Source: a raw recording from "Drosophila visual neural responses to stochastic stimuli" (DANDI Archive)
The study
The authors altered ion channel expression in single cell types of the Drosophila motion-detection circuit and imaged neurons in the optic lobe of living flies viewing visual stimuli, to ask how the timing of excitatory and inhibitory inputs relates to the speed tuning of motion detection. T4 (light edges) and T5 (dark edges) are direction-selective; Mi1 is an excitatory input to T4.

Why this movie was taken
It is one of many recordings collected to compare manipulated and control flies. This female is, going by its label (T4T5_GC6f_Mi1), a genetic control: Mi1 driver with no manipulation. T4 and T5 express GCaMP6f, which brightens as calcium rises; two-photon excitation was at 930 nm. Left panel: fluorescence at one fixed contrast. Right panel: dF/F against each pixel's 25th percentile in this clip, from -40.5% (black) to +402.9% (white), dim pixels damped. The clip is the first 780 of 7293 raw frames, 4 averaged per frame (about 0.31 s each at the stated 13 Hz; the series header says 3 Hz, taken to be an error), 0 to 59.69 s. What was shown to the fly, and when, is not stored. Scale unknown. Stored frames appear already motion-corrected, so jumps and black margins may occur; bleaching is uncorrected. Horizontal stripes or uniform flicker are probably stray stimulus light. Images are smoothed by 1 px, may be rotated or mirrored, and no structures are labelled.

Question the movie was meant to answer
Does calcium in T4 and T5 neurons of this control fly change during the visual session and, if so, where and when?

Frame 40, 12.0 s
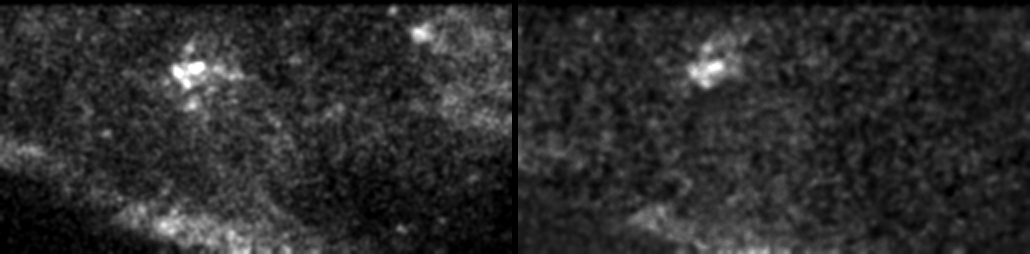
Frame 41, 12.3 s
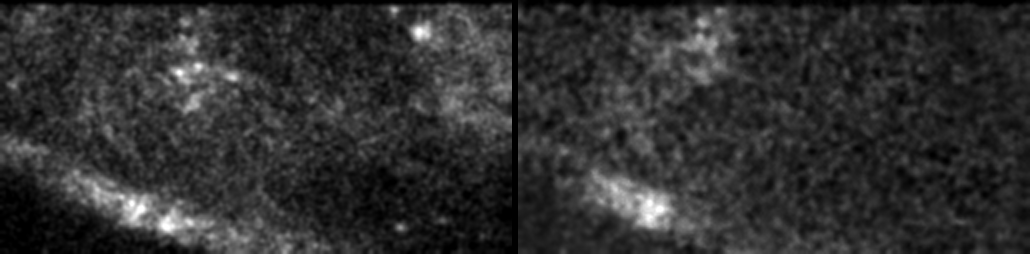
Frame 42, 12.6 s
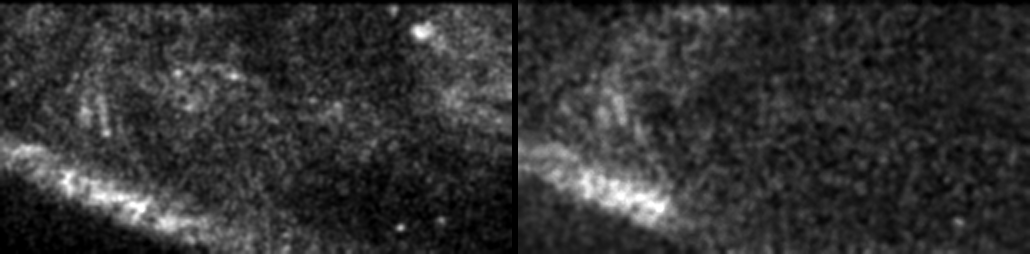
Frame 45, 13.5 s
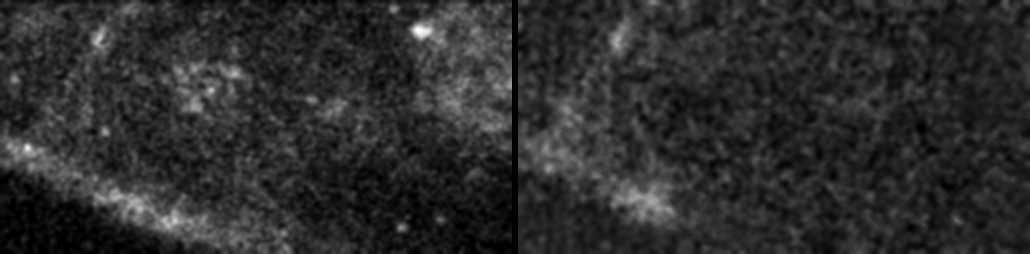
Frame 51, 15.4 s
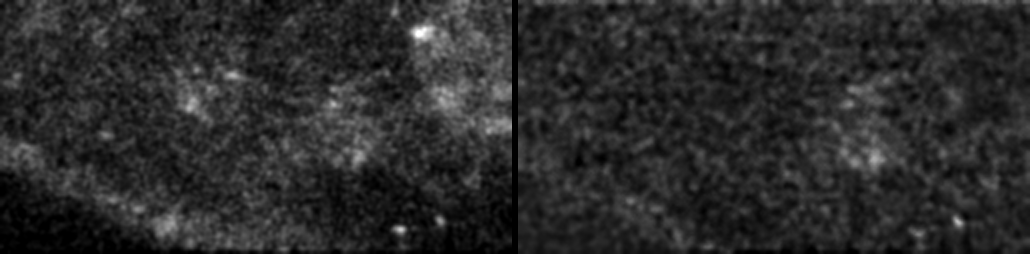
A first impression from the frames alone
The same compartments light up in one order and later in the reverse order. Seen: far fibres and deep neurites lead, and the near margin and fan side come last, at about 10.8-12.9 s. Fan and near margin lead, and deep neurites and the far straight fibre come last, at about 33.2-35.4 s. Inference: two edges crossed matching retinotopic maps in roughly opposite directions. The reversal holds in several compartments at once, so fixed response delays or tissue shift explain it poorly. Direction-selective terminals should favour one of the two sweeps, so this clip could already separate direction-tuned from untuned parts.

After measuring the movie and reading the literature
Calcium sweeps one way, then back
In a living fly's motion-detecting neurons, activity crosses the tissue in about two to three seconds and, some 22 seconds later, crosses the same places in the opposite order, as expected if edges moving in opposite directions crossed a brain map of visual space; a clear whole-field version was seen in 2 of 6 flies examined.

T4 and T5 cells form an ordered array in which neighbouring cells look at neighbouring points in space. An edge crossing the eye should light them one after another, and an edge going back should light the same cells in reverse order.

What could not be tested comes first. The stimulus is not stored, and the full recording with repeats was not supplied. The order of activity is seen; its cause is inferred.

The order does reverse. Around 11-13 s, deep neurites beside the dark gap light first, then the cluster, then the thin fibres and left margin. Around 33-35 s the fan and margin lead and the deep neurites close the sequence. Among 153 blocks active both times, 98% of block pairs invert their order, and all five compartments invert internally. Tissue movement is at most about two display pixels, and averaging four raw frames blurs timing but cannot invert it. Two facts weaken it: the far-left margin is briefly active before the first sweep, and including those frames lowers the inverted share to 90% and nearly removes the reversal within the margin.

Of five other flies, one repeats this clearly: single curved neurites light in turn and later in reverse, with 99% of pairs inverted. Four do not show it clearly over the whole field. One of these is a Mi1 control that responds at the same times; another, a Tm3 RNAi fly, shows only a suggestive band that I chose by eye. The reversal is therefore counted in two of six movies, and I claim it for those alone. Fly-to-fly differences in imaging plane or view may explain the others, but that is untested.

The three Mi1 controls share their activity time course more than shifted copies do, so an imposed stimulus sequence is likely. Oppositely moving edges over a retinotopic map are the best explanation. The further idea, that this clip already separates direction-tuned from untuned parts, is not supported: few blocks differ strongly between sweeps, and a single pass each way cannot separate direction from contrast polarity.

The biology is known. In blowfly medulla, edges moving up and down were reported to activate structures consecutively, in opposite order. In Drosophila T4/T5, moving edges are routinely used to pick cells and map receptive fields in a retinotopic array. The source paper could not be opened. What remains new is only the view of dendrite-side margin, neurites and terminals reversing together in one plane, with the identity of those parts itself inferred from their shape.

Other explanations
1. Tissue shift or focus change: about 0.01. Residual shifts at most 2.2 display px, a fixed spot is stable, distinct fibres light in turn.
2. Fixed response delays: about 0.01 as the main cause. They predict the same order twice; 98.1% of block pairs invert. A small common lag along part of the margin (t1+t2 up to about 2 frames late) may be a minor contribution.
3. Spontaneous or self-motion-driven wave: about 0.04. It does not predict shared clock times in three Mi1-control flies, but the stimulus is not stored and this cannot be excluded.
4. Chance ordering in smooth data: about 0.03. The random-window null is broad and the shift null is weak in rec_15982937, where 1.8% of shifts are as negative; but superblock permutation and bootstrap reject it in both movies.
5. Different contrast polarity or cell subtype in the two sweeps: not exclusive and untested. It may set which pixels respond, but not the reversed order of shared pixels.

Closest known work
Nearest: PMC3466426 (opened). Blowfly medulla with a calcium dye; vertically moving edges gave 'consecutive localized activation' of tangential structures, with the Y-time pattern tilted one way for upward and the other for downward motion (its text on Fig. 7A). Same: activation order reverses with edge direction. Different: other species, mixed medulla neurons, known stimulus, not seen for horizontal edges.
PMC8769539 (opened): Drosophila T4/T5 GCaMP6f terminals; ON and OFF edges in several directions; response timing used for clustering and receptive-field mapping; T4/T5 stated to be retinotopic. Different: no reversing sweep over neurites in the passages read.
PMC13211874 (opened): T4/T5 recordings always began with ON and OFF edges in four directions for ROI selection. No sweep reported in the passages read.
PMC5047565 (opened): T4/T5 terminal maps for motion directions; no order of activation in the passages read.
PMC10522332 (opened): edge responses label T4 and T5 ROIs.
What is left as new: only seeing the reversal across margin, neurites and terminals of T4/T5 together in one plane.

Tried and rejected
Plane fit of latency in wide windows: poor for event 1 (R2 0.09) because earlier and later activity enters. Random-window null: too broad, and its extremes overlap the events; shift null used next, then superblock permutation and bootstrap. Amplitude index as a test of direction tuning: inconclusive. Centroids in rec_15983199 bands: no clear reversal. Centroids in rec_15982828: post hoc and only partly monotonic. Fixed windows are doubtful in the CT1 and Mi4 movies, whose activity is near-continuous or differently timed. The narrow windows in the main movie were chosen after seeing the sweeps; the wider ones give a weaker but same-signed result.

